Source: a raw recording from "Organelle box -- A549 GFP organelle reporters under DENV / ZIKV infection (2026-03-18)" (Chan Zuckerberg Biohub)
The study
Live A549 human lung adenocarcinoma cells, each well carrying one of six GFP-tagged organelle markers, were imaged in 3D every 6 h on a spinning-disk confocal in two uninfected control wells and in dengue- and Zika-virus-infected wells. The collection allows an organelle marker and cell appearance to be compared across these conditions.

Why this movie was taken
It is one of nine fields of the Zika-infected well D4 with this marker, not chosen for what it shows. Left: GFP-tagged ATG101, a marker for autophagosome formation sites (maximum projection, which may miss part of the cells' depth; gamma 0.7; brightest parts can saturate). Right: label-free phase of the same field, one plane, reconstructed from brightfield. Scale 0.353 µm per pixel. Only four frames, at 0, 6, 12 and 18 h after the first; filming began a few hours after virus was added, dose not given. No channel reports which cells are infected. Cells can move, divide or detach unseen between frames, and bleaching, drift and focus are uncorrected. Fields of one well may overlap and are not independent replicates.

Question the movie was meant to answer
Does the amount or distribution of the ATG101 signal, or the shape, number or condition of the cells, change over 18 h in the Zika-infected well, and does any change differ from uninfected wells?

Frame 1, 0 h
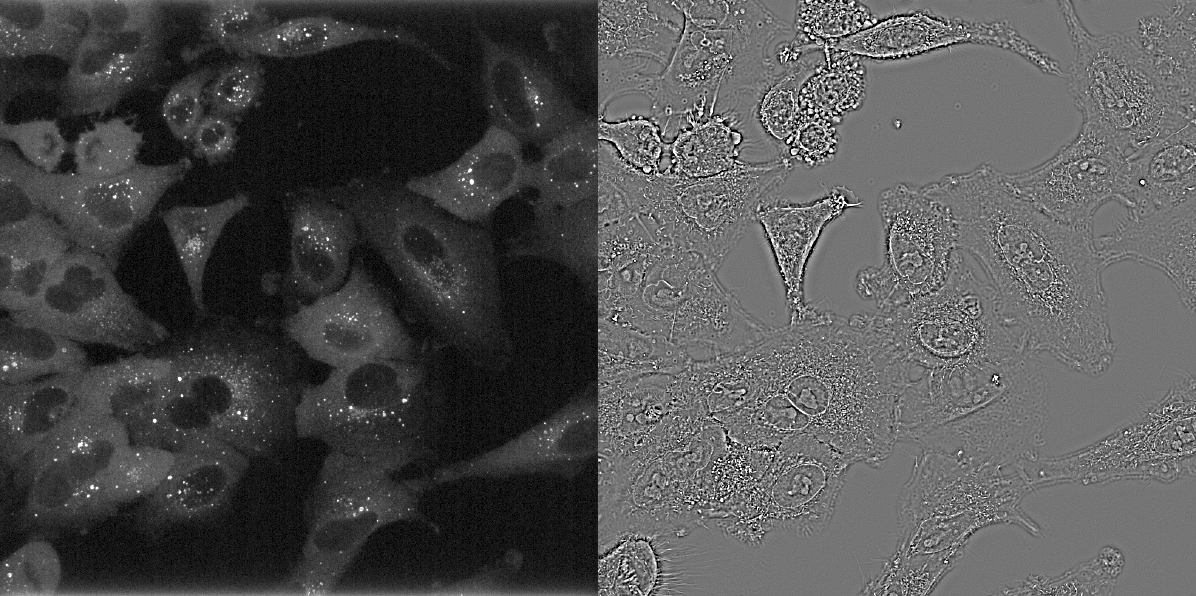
A549 lung epithelial cells carry ATG101 in the ULK1 complex with ULK1, FIP200 and ATG13. In other cells, much of this complex is cytosolic; when mTORC1 activity falls or cargo recruits it, it gathers at sites on or near the ER, helps start an autophagosome and then leaves, its partner ATG13 staying only about 3 min (PMC7138195). Zika virus remodels the same ER for replication and, in other work, can both induce autophagy and disable parts of it, for example by cleaving the ER-phagy receptor FAM134B (PMC6971992). The experiment asks whether that conflict alters ATG101 or cell condition; with 6 h sampling, it can compare puncta abundance but cannot follow individual assembly events.

Most cells are spread and adherent, with intact-looking nuclei; they cover about 80% of the field. ATG101 fills their cytoplasm diffusely and is weaker in nuclei, while puncta gather mainly around the nucleus. Several cells already hold them on one side of it, and a triangular cell packs them tightly. Some puncta are probably initiation sites; larger, brighter ones could be tag aggregates or lysosomal material.

Two adjoining compact cells at the left look different: diffuse ATG101 is bright, puncta are few, and each holds a curved, ATG101-poor band that could be condensed chromatin. They are probably sisters leaving mitosis, when autophagy initiation is repressed in other cells (PMC7138195). The compact, beaded cells at the top keep puncta and a clear nucleus, and may be loosely attached or stressed. With virus already present for hours, this is an early reference, not an uninfected baseline, and none of these differences identifies infected cells.

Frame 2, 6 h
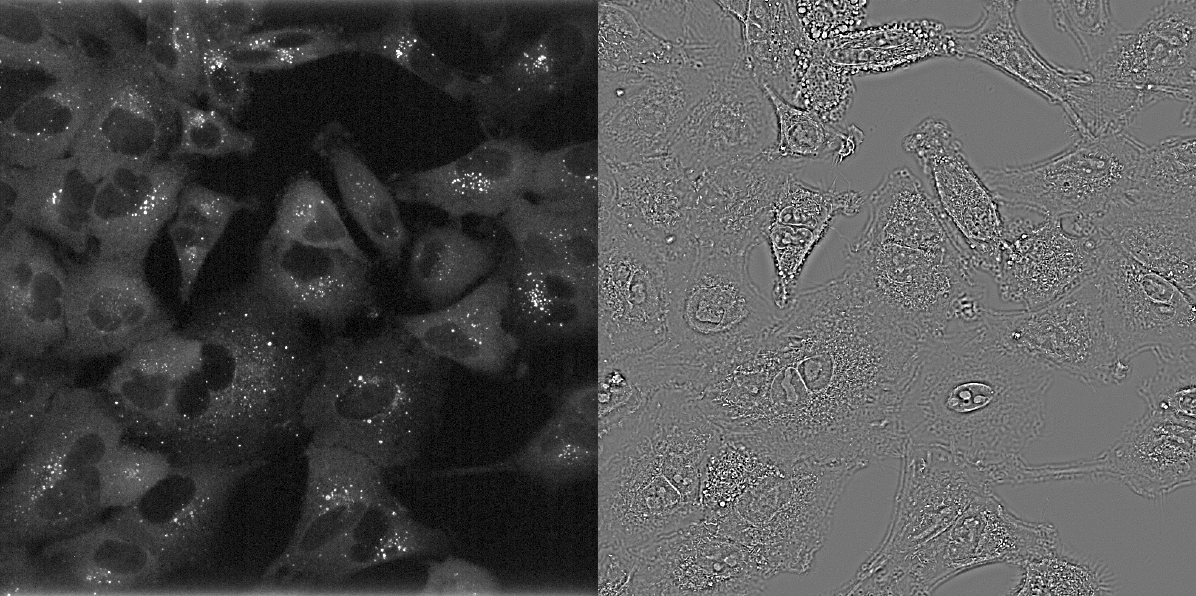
The A549 layer is growing and spreading, with cover up from about 80% to 88% and no wave of cell loss. Several places that held one nucleus now hold two side by side: the triangular cell, with a border between them, the elongated cell at the top, and a spread cell near the bottom. In the triangular and bottom pairs the puncta sit on the outer flanks, as expected if each daughter gathers organelles near its own centrosome. Unseen division is the simplest reading, though a neighbour moving in could mimic any one case. The bright, compact pair at the left is gone and flat cells cover that area, fitting sisters that respread after mitosis, though unseen detachment or migration is possible. The granular group at the top persists.

ATG101 is still largely cytosolic. Puncta per cell-covered area have not changed, but they lie closer together, with about 3.7 neighbours within 5 µm against 3.1 before. One-sided juxtanuclear clusters, already present at 0 h, are therefore tighter, notably near the right edge, while the large binucleate cell keeps its puncta spread widely through the cytoplasm beside its nuclei. Such clusters could be initiation sites concentrated near the centrosome, but autophagic or lysosomal material or tag aggregates gathered there would look similar. They do not show increased autophagic flux or virus-driven ER remodelling. Without an infection marker, none of this can be assigned to Zika.

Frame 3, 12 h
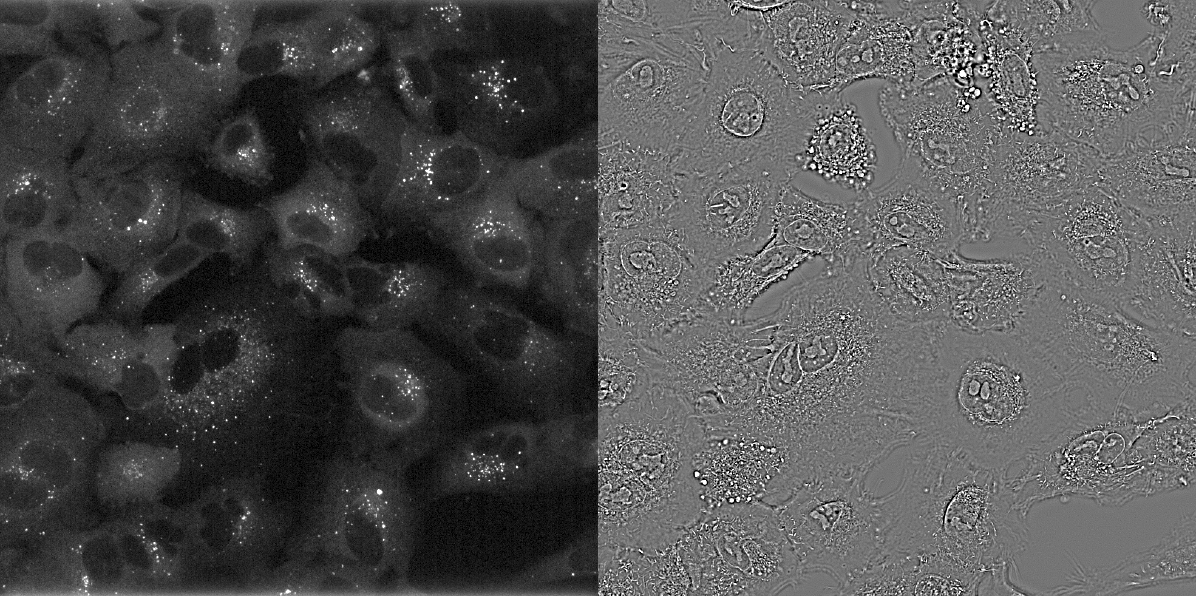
The A549 layer keeps closing its gaps: spread cells now occupy most of the upper central space, where a thick, elongated cell had stood, and cover reaches about 97%, although open ground remains at lower right. Migration, flattening and division could all contribute, and crowding alone can change cell height and organelle placement. Where the triangular cell held two nuclei, two elongated cells now lie end to end with their puncta at the far ends; they are probably its daughters pulling apart.

ATG101 remains mostly cytosolic, with one-sided juxtanuclear clusters in many cells and no more puncta per cell-covered area than before. The flat cell just right of the binucleate giant has drawn most of the puncta that lay along an arc of its nucleus into one patch, with a brighter, more granular rim around the nucleus. It held a one-sided band at 0 h too, so this looks like organelles shifting around the nucleus rather than a first gathering; local thickening could add to it. The giant's puncta spread over tens of micrometres but now form a broad cloud on one side of its nuclei, so it too is polarised, only loosely.

A compact, knobbly cell in the remaining upper gap still holds diffuse ATG101 and a cluster, suggesting its membrane is not grossly leaky; another beaded cell stands at lower left. Beaded material in the top group may be blebs or debris, indicating local damage, but Zika is only one possible cause.

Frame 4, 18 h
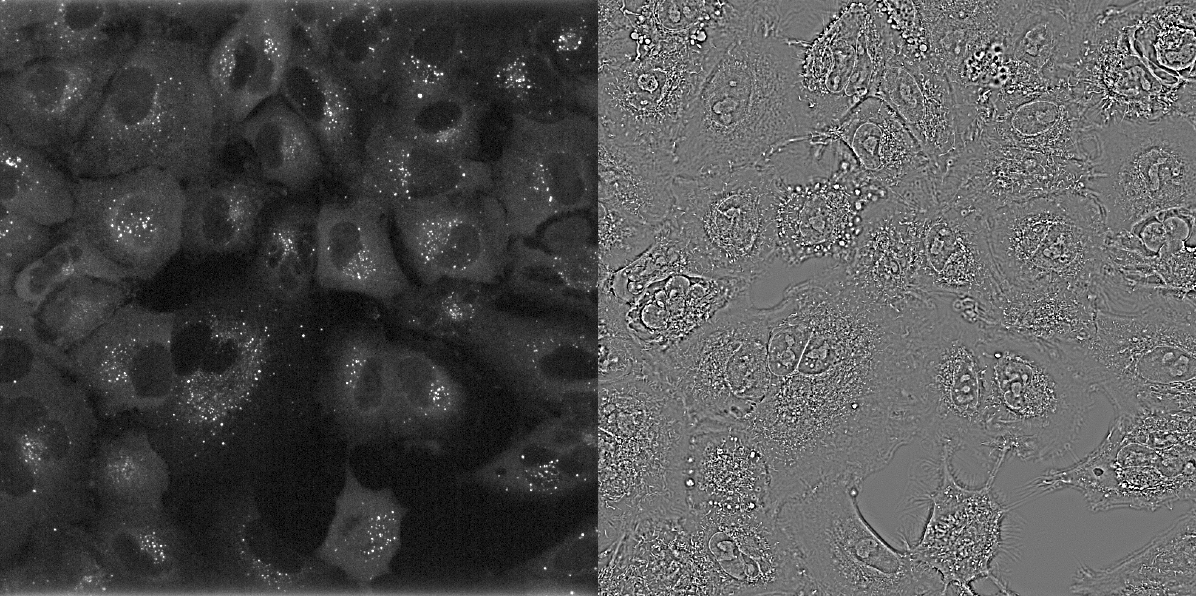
The A549 layer is still mostly adherent and almost fully covers the field, but remodelling now runs both ways. Cells fill much of the upper gap, while near the bottom a spread cell has probably contracted into a spiky shape with retraction fibres, opening ground around it. It keeps diffuse ATG101 and puncta, so its membrane is probably intact; migration, preparation for mitosis or stress could explain this.

Where the flat cell right of the giant had one nucleus, two now lie side by side with puncta on their outer flanks. It probably divided unseen, with each daughter's organelles gathered near its own centrosome, though a neighbour could have moved in.

A few cells, at left, right and upper right, show smooth, rounded outlines. At the right edge a dark, ATG101-poor crescent surrounds a rounded cell body, as if one cell sits in or against another; at left the outlines have no matching ATG101-free holes, although a projection can hide them. Overlapping or enclosed cells therefore explain these better than large ER vacuoles, which Zika causes in other cells (PMC6971992). One central cell does have ATG101-free holes beside its cluster, and similar holes were present at 12 h; these could be ordinary vacuoles.

Elsewhere, clusters remain common, the giant keeps its broad one-sided cloud, and neither puncta per cell-covered area nor typical diffuse ATG101 departs from the earlier range. None of these changes identifies infected cells.

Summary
ATG101 is part of the ULK1 complex, which in other cells starts autophagosomes at ER-associated sites and leaves within minutes (PMC7138195). Sampling every 6 h therefore gives snapshots of puncta, not assembly events. At 0 h, A549 cells hold ATG101 mainly in the cytosol, with puncta often on one side of the nucleus; a bright, puncta-poor pair is probably leaving mitosis, and a few compact, beaded cells stand among spread ones. By 6 h, at least three places that held one nucleus hold two, probably after division, often with puncta on the outer flanks, and clusters are tighter. By 12 h, cells have filled most gaps through spreading, migration and probably division. By 18 h, two nuclei replace one beside the binucleate giant, a lower cell has contracted onto retraction fibres, and a few cells show rounded outlines. The layer stays largely adherent. Some puncta may be aggregates or lysosomal material, so their position does not measure autophagic flux.

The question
Within this field, cell cover rises from about 80% to 96% and cell number rises too, while puncta per cell-covered area stay level (15.4–15.7 per 1000 µm²) and typical diffuse ATG101 shows no steady trend; only the brightest cells dim as compact cells flatten. Puncta lie closer together with time (2.2 to 2.9 times random crowding). Compared with four fields from two uninfected wells, no change can be called specific to Zika. Those controls also gain cover, hold one-sided clusters, beaded cells and multinucleate giants, and crowd their puncta 2.4–2.8 times at 18 h; a second Zika field did not tighten. Puncta density is higher here than in controls (8.7–11.9 at 18 h), but was already so at 0 h (10.2–12.0 in controls), and cell density and expression differ between wells. In the second Zika field it rose from 12.0 to 15.3, so a modest well effect remains possible. Rounded outlines or large holes at 18 h were clearer in both Zika fields than in controls, most of which are less crowded. There is no widespread death; in A549 cells the difference from uninfected cultures was largest about 3 days after infection (PMC9431523), so this window may be too early. No channel marks infected cells.

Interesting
1. The binucleate giant keeps two adjacent nuclei and spreads its puncta over tens of micrometres, gathered by 12 h into a broad cloud on one side. Uninfected multinucleate giants show similar clouds, so cell size or ploidy is a likelier cause than virus. Extra or clustered centrosomes might set the pattern; that is a guess. Stain γ-tubulin, microtubules, LC3 and LAMP1 in mono- and multinucleate cells, and depolymerise microtubules.

2. Nuclear pairs with puncta on their outer flanks appear beside the giant at 18 h and in other places by 6 h. Organelles holding ATG101, or the sites where it assembles, may re-form near each daughter's centrosome after mitosis; the bright, puncta-poor pair at 0 h, like mitotic cells in an uninfected field, fits a pause in assembly. Division is likely; the mechanism is a guess. Image every few minutes with nuclear and centrosome markers.

3. Smooth rounded outlines appear in a few cells at 18 h, one framed by an ATG101-poor crescent, and one central cell has ATG101-free holes at 12 and 18 h. Overlap or one cell enclosing another fits the outlines; the holes could be vacuoles. Confidence is low. Combine ER, endosomal and membrane markers with Zika antigen staining, in infected and density-matched control wells.

